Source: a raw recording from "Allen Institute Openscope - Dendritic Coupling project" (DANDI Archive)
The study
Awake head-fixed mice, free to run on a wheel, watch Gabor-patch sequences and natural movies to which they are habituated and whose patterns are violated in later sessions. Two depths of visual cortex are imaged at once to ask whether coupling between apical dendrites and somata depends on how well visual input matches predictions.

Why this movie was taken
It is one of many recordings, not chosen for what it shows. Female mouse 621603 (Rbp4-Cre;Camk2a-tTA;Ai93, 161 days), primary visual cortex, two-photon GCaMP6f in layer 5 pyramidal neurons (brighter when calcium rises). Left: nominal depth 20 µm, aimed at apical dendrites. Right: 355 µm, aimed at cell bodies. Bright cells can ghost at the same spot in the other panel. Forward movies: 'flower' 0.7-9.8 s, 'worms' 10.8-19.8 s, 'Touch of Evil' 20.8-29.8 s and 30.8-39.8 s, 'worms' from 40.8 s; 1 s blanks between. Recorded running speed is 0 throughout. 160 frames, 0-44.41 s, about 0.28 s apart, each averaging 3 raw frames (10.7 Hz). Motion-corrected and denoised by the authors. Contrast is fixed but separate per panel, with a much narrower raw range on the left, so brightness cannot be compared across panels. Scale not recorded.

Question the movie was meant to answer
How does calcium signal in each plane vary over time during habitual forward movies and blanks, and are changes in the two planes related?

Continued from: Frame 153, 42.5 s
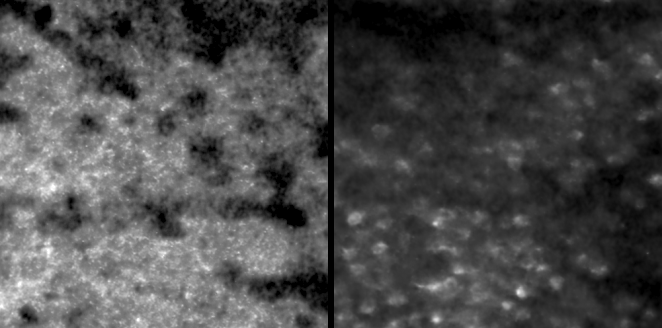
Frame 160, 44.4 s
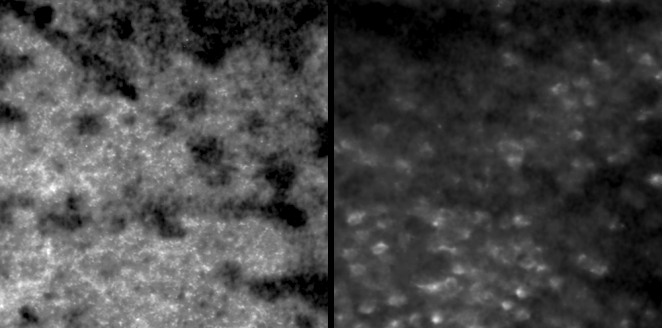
Layer 5 firing stays sparse as 'worms' continues, again moving through scattered single cells rather than recruiting the population. A lower-right soma rises at 42.7 s, is brightest at 43.0 s and has largely faded by 43.9 s, as after a brief burst. A small structure near the top follows at 43.6-43.9 s, then a right-side soma at 43.9-44.1 s; both are faint by 44.4 s. The brighter lower-right soma from 41.6 s declines slowly, through residual calcium or occasional further spikes. The curved profile's rounded end, which fired about 3-4 s into the first 'worms', stays quiet at the same delay, so this showing still does not follow the earlier one.

In the tufts, a short segment beside a mid-plane vessel shadow is lost by 43.6 s with no bright soma opposite. Dendritic calcium may have decayed, but the shadows change too, so focal drift is an alternative.

The background of both planes sinks together to near its lowest level. Tuft and deep populations thus keep a shared slow rise and fall through the end, although single somatic bursts still have no tuft partner that can be told from a ghost.

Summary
Layer 5 pyramidal neurons combine input to their somata with input to apical tufts in layer 1; GCaMP6f reports slow calcium traces of activity in each. In this still mouse, the deep population fired sparsely and in turn, usually a few strong cells at once, with bursts fading over about a second and some cells active longer. More cells joined just after 'flower' onset (peak near 1.1 s), late in 'flower' (8.1-9.2 s, the largest), around 'worms' onset (10.9-11.5 s), in the blank before 'Touch of Evil' (20.4 s), around its second onset (30.7-31.3 s), late in that showing (37.7-38.0 and 39.7 s) and after 'worms' began again (41.1-41.6 s). Lulls came near 12-16, 28 and 36 s. One sequence recurred: many of the same somata, in similar order, fired after the onsets of 'flower', 'worms' and the second 'Touch of Evil'. The tuft felt brightened broadly at 8.7 s and, more weakly, at 31, 38 and 40 s. Several other tuft patches mirrored deep somata and were probably ghosts, and slow focal drift probably changed which branches were sampled.

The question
The movie answers partly. Somatic calcium turns over cell by cell in movies and blanks alike, but not at random: three of the four complete movies shared a sequence lasting about six seconds, and the first 'Touch of Evil' joined only parts of it, from about 4.5 s. Offset recruitment was inconsistent. At the population level the planes are related: outside the strongly active somata, the tuft and deep backgrounds rise and fall together with no detectable lag at 0.28 s (correlation about 0.9, with or without the 8.7 s event). The tuft changes exceed what the weak ghosts would add. Shared brain movement or blood-flow changes could contribute, so this is correlation, not proof of soma-tuft coupling. Cell by cell, no tuft branch could be matched to its soma, and strong single-cell bursts such as those at 14.5 and 23.5 s had no tuft partner distinguishable from a ghost. In other work on single V1 layer 5 neurons, nearly all tuft events were also seen in the soma while about 40% of somatic events faded toward the tuft (PMC6974354), which would fit broad population coupling with many unmatched somatic bursts.

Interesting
First, a sequence ignored which movie was playing. Twelve cells fired around both the 'flower' and second 'Touch of Evil' onsets in nearly the same order (rank correlation 0.90), and one left-side soma fired about 4.6 s into each of the first four movies. Yet the two showings of 'worms', and the onsets of the two showings of 'Touch of Evil', did not match. Taking the stimulus log at face value, time since onset, expectation or an internally recalled pattern gated by state fits better than image content. Confidence in the recurrence is high, in its cause low. Many repeats in shuffled order, longer blanks, and pupil and eye tracking would separate these.

Second, short tuft segments brightened without bright deep partners at 8.1-8.9, 37.7-38.0 and 39.9-40.2 s, during or just after strong deep activity. They may be feedback-driven dendritic events or branches invaded by back-propagating spikes. I am fairly confident of the flashes, less of their cause. Sparse labelling with whole-cell dendritic tracing, ghost subtraction and focus tracking could decide.

Third, a right-edge soma and one near the lower border stayed bright throughout, while most cells flickered. They could fire tonically, hold high resting calcium or express more indicator. The persistence is clear; its cause is not. Cell-attached recording, or imaging with a calcium-insensitive reference fluorophore, would distinguish these.

